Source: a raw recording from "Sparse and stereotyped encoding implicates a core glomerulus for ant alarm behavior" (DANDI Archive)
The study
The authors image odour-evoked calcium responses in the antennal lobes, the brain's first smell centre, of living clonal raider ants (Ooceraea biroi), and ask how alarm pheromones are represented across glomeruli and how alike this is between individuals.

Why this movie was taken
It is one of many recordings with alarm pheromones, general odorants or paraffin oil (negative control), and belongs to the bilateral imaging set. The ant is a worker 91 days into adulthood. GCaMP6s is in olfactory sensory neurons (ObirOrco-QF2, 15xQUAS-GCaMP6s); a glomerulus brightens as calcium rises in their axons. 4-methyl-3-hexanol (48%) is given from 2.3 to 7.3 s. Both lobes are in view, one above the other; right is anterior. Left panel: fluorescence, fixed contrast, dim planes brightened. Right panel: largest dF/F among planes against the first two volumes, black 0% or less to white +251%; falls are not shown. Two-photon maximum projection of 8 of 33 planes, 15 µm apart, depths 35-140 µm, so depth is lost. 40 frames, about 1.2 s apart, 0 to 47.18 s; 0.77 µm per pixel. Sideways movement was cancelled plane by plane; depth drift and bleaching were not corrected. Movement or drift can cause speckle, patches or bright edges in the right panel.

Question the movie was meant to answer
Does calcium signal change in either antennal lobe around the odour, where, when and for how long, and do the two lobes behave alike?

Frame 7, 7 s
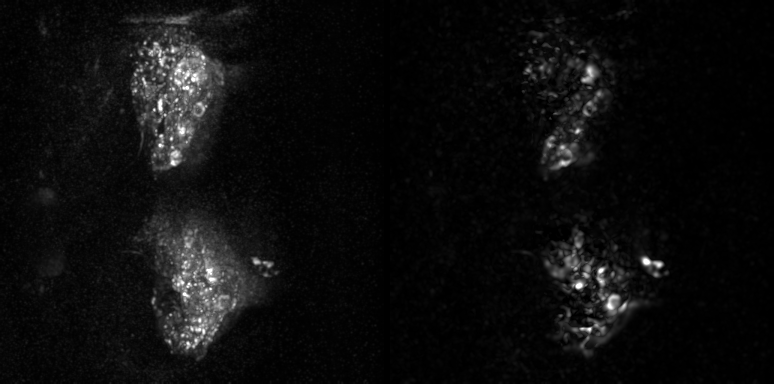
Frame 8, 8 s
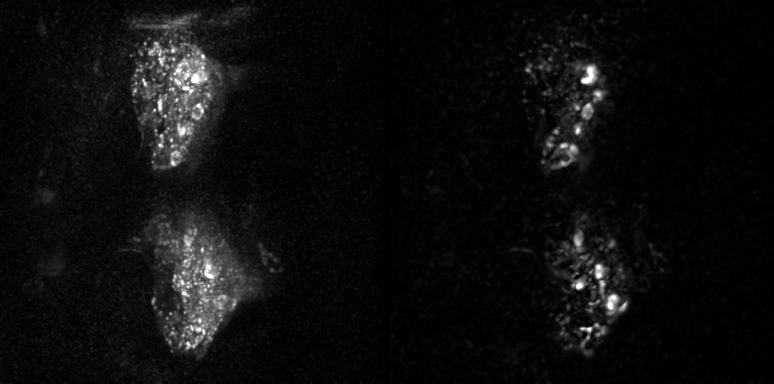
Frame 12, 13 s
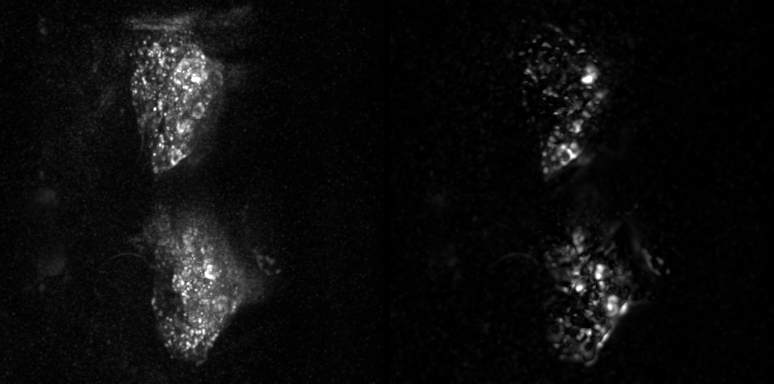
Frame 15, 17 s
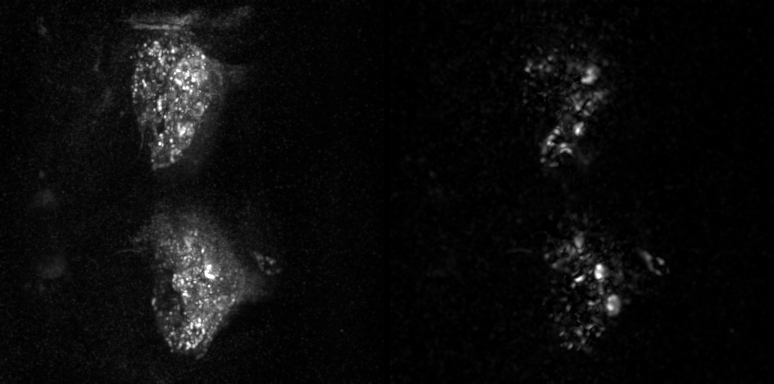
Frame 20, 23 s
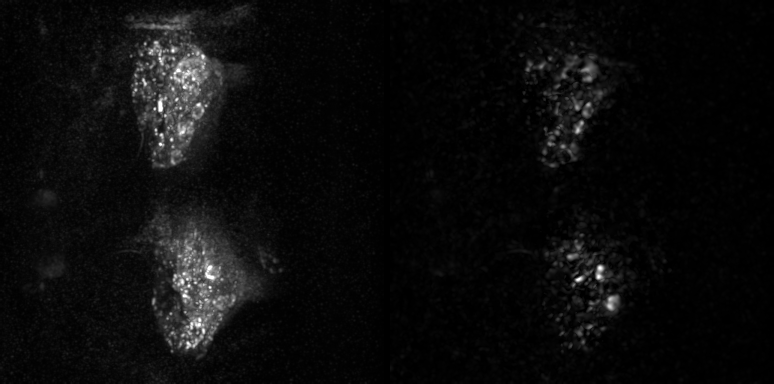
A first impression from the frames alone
One glomerular site keeps calcium raised long after its neighbours and peaks well after the odour command ends. Seen: the doublet becomes recognisable near 7 s, is brightest near 15 s (about 8 s after offset), keeps its place through repeated depth displacements, and stands out until the mid-30s. The anterolateral oval is about half gone by 25 s, and the midline oval is already weak by the early 20s. Its dF/F falls smoothly while the tissue rocks. Known: GCaMP6s decay alone is usually a few seconds at most, so about 25 s needs another cause. Inference: a more sensitive receptor still detecting lingering odour, tonic firing, slow calcium clearance or indicator saturation. A prolonged channel could carry persistence of an alarm state. Caution: the site overlies a bright raw profile, so slow drift may add to the late signal.

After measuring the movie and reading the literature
One ant smell-centre site stays lit longer
In one ant, after a five-second puff of alarm scent, one site in a smell centre stayed lit longer than its brightest neighbour in both of the two recordings and not after plain oil, but it is not clearly the slowest site of all and the cause is untested.

A five-second puff of an alarm compound lit several glomeruli in each antennal lobe of one ant. The first reader saw a doublet in the lower lobe outlast its neighbours. In the dF/F panel it does outlast the bright anterolateral oval: its signal halves at about 33 s against 25 s. This repeats at the same place in the second trial, so 2 of 2 trials in 1 ant, with decay ratios of 1.6 to 1.9 whose intervals exclude 1 in 4 of 4 analyses. With paraffin oil, 0 of 1, the site shows no sustained rise.

The stronger claim, one uniquely persistent site, fails. Compared with all six other sites, the doublet is separably slower in 6 of 6 and 4 of 6 comparisons using all pixels, but only 3 of 6 and 4 of 6 on unclipped, ring-subtracted pixels, and 2 of 6 and 0 of 6 in the left panel. The left panel does not confirm even the oval comparison in the second trial (1.17 [0.87-1.48]). The midline oval is not separated there either. The peak near 15 s is the flat top of a clipped plateau from about 8.5 to 19 s.

Could the processing have made it? Partly. Both panels are maximum projections of 8 of 33 planes without depth correction, so movement appears as a rise, and both clip at this site. Unclipped pixels keep the order against the oval. Displacement explains little in the odour trials (r = 0.24, -0.31), though with oil the small residual did follow displacement (r = -0.70). Drift probably adds to the late signal in the main movie, but is unlikely to be the whole effect.

The cause is untested. Every site has a long tail, about 9 to 17.5 s. Once below 60% dF/F, doublet and oval fell equally fast in the second trial, 7.3 s each, and some upper-lobe sites fell more slowly from half to a quarter of their peak. This fits a strongly driven site held at the top of its range while a 48% dose clears, better than a special slow neuron type, which remains possible. Other ants have slower sites beside a fast oval, but I cannot say they are the same glomerulus.

Prolonged, glomerulus-dependent calcium in olfactory axons is known in flies (PMC5960692), and a slowly declining response in one alarm glomerulus of old ants is reported by the same group (PMC11265976). What is left is a small within-animal instance with another odour. The source paper could not be opened and may already plot it. I rate it ordinary unless registered volumes, a dose series and odour measurements show otherwise.

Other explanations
1. Strong drive, with lingering odour and/or saturation (about 50%, preferred). For: flat top 8.5-19 s, tails at all sites, 48% dose, equal 60-to-30% fall in rec_16002231. Against: the oval has a similar clipped peak (188-202% vs 196%; 151 vs 149%) and falls earlier; the doublet's half-rise is not earlier than its neighbours', as high affinity might predict, though within one 1.2 s volume.
2. Slow receptor termination, tonic firing or slow calcium clearance in one OSN type (about 15-20%). For: the same site twice, later unclipped peak. Against: not separable from upper-lobe sites, no slower fall at equal absolute level in rec_16002231.
3. Depth drift as main cause (about 15%). For: no 3D correction; frame correlation to baseline 0.61-0.78 in main; motion spots persist; with oil the small residual at the site does follow the displacement proxy (r = -0.70, SD 2.9%), so the site can be moved. Against: in the odour trials r = 0.24 and -0.31; at 27 s in rec_16002231, correlation 0.90 and the site is still at 64%; fall to about 11% by the end; no sustained rise with oil.
4. Display clipping or maximum projection as main cause (about 10-15%). For: heavy clipping; maximum across planes turns movement into rise; left panel is weaker in rec_16002231. Against: unclipped pixels keep doublet slower than oval, 2 of 2 trials.

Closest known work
Nearest, opened: PMC11265976. Same group, species, indicator, dose; plots single-glomerulus time courses and reports that 3-hexanone responses in PGb decline more slowly in old ants. What is left: a different odour and a comparison between two sites within a lobe, in one ant.
PMC5960692 (opened): fly ORN axons show on, off and prolonged responses (medians 25, 44, 27%) that differ by glomerulus and odour, with PID-checked pulses; most positive responses return to baseline within 20 s. So glomerulus-specific prolonged OSN calcium is known; only the species and odour are new here.
PMC6581506 (opened by keyword): fly ORN axon calcium sustained beyond firing and sensor kinetics during background odour; not an after-odour tail.
PMC3499765 (opened by keyword): OSN dynamics depend on receptor type in flies, by its title; the passage read concerns inhibition lasting longer than excitation.
PMC10334690: source, could not be opened.

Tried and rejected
Uniqueness: rejected by comparison with six sites; my earlier wording that no upper-lobe site was as slow rested on point estimates whose intervals overlap (for example 17.5 [15.3-19.9] vs 19.8 [16.3-22.7] s in rec_16002231).
Peak at 15 s: rejected, clipping.
Upper-lobe partner: not assignable; no left-right claim.
Other ants: rec_16005234 has sites with tau 19.5 [15.0-25.3] and 23.8 [20.1-27.4] s vs oval 14.6; rec_16005201 has 25.8 [19.7-48.7] and 29.8 [21.1-57.0] s vs oval 10.7, with jumpy traces. Not matched.
Isopropanol: I fitted three chosen sites. Of 14 detected, 12 had late/early ratio 0.11 or less, but two had 0.61 and 0.45, beside a persistent patch that may be drift.
Oil: a brief rise of the whole lobe to about 20% around 5 s, of which 7% or less is above the local ring at the doublet.
Left panel, gamma undone: also tried on all sites; unstable for dim upper sites (tau 22-40 s), so weak evidence either way, but it did not confirm the second trial.
Point at y286, x189: rejected as motion.

